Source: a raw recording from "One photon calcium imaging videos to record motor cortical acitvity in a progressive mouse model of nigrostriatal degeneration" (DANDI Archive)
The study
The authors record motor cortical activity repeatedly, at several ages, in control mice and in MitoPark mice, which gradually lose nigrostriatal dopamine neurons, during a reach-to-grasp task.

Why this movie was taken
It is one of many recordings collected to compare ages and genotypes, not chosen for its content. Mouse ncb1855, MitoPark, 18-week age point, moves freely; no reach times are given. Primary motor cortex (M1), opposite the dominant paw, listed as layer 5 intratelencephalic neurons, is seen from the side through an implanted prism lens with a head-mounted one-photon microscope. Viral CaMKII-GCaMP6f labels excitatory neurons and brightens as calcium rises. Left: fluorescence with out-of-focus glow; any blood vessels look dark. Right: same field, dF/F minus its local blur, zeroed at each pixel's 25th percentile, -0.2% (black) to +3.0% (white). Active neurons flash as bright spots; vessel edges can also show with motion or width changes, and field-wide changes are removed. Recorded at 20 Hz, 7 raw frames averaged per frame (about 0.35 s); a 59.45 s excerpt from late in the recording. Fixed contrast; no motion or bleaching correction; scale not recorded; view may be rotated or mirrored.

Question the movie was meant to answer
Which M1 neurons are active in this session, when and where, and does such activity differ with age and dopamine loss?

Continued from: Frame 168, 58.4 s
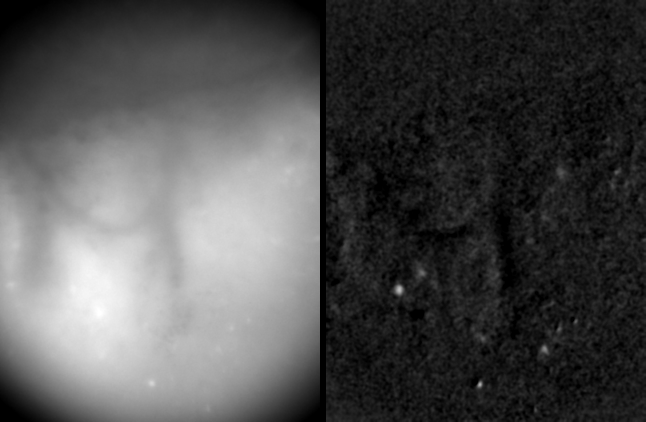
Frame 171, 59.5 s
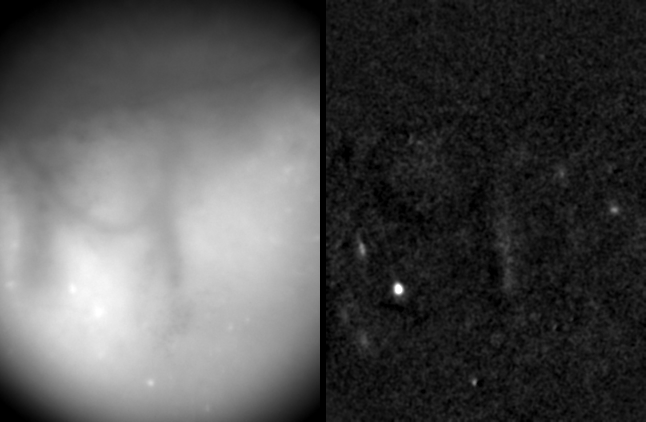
One neuron in the brightest tissue now fires hard while the rest of its cluster falls quiet. The cell that had just taken over brightens by 58.8 s and stays intense through 59.5 s, now standing out clearly in raw fluorescence, so repeated spiking is probably adding calcium faster than pumps clear it. It holds its place as the central vessel's dark flank gives way to a bright band between 59.1 and 59.5 s, which makes movement a poor explanation. The compact cell it replaced fades in steps and is lost by 59.5 s, completing the hand-over.

Across the vessel, a separate soma-like spot appears at 59.5 s, probably the start of a burst, while the softer persistent spot stays weak. An elongated spot by the outer vessel appears in the same frame, but with the tissue shifting it could be a vessel edge.

The excerpt thus ends with sparse, staggered firing; without reach times or controls, it cannot show what dopamine loss changed.

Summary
Excitatory neurons in this motor cortex fire sparsely and in turn. Spiking admits calcium, GCaMP6f brightens, and the signal fades once firing stops and calcium is cleared. One edge cell was active from the start, stayed very high from 3.5 s and faded by 10.5–11.9 s, probably through repeated spiking. Different neurons across the central vessel held plateaus at about 23–26 s and 30–33 s. A cluster in the brightest tissue fired in bouts at about 1–3, 4–6, 10–12, 16, 20–22, 25–27, 33–35 and 40–51 s, and again from 57 s, with changing members, some of which returned. Near-silence intervened at 12.9, 38.5 and 54.6–56 s, and the cluster was also quiet at 29 s. The movie ended with one cluster cell firing strongly.

A bent streak stayed raised, at varying strength, until about 42.5 s, then was replaced within 1–2 s by a dark line of the same shape. It was probably a small blood vessel rather than a neurite. Vessel bands and paired edges repeatedly appeared and reversed, for example at 8.4–9.4, 18.9–20.6 and 36.7–38.5 s, probably as animal movement shifted the brain. Cluster bouts had no fixed timing relative to these shifts.

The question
The movie answers this partly. It shows where and when soma-like sources become active: the edge cell at 0.0 and 6.3 s, the across-vessel cell at 31.8 s, the cluster at 16.1 and 33.6 s, and its dominant cell at 59.5 s. The frames at 12.9 and 38.5 s show the quiet periods. Steadily bright cells cannot be called active, and cells with small or constant signals may be missed. Layer 5 intratelencephalic identity comes from the listing, not from the images. Without reach times, no activity can be tied to reaching. A 14-week excerpt from the same mouse is similarly sparse, and one 18-week control mouse shows many more bright spots, but single excerpts that differ in labelling and optics cannot show effects of age or dopamine loss.

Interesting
1. Cluster cells hand over activity (20–24, 44.8–46.2, 57.7–59.5 s), and some fire in more than one bout (20.3 and 33.9 s). They overlap more often than when each spot's timing is shuffled, although glow between neighbours inflates this; spots across the vessel do not. They may share input or recurrent excitation while intrinsic or inhibitory limits end each burst. Confidence is moderate for the pattern, low for mechanism. Motion-corrected source extraction could firm up the pattern; paired recordings or local inactivation could test the mechanism.

2. The bent streak is probably a small vessel whose blood content changes. It follows a thin dark line in the raw fluorescence that continues beyond it, a similar line lies beside the same bright spot at 14 weeks, and three different somata flash near one end. Spontaneous capillary stalls lasting seconds are known in awake mice (PMC12340613); loss of red cells from the segment until about 43 s is one guess. Confidence is fairly high for a vessel, low for the cause, and an overlying neurite is not excluded. Labelling the blood plasma and imaging red cells would decide.

3. A few neurons sustain seconds-long plateaus while close neighbours flash briefly. They may receive persistent drive or differ in excitability or calcium buffering. Confidence is high for the durations, low for the cause. Simultaneous electrophysiology, aligned to behavioural video, could distinguish these.

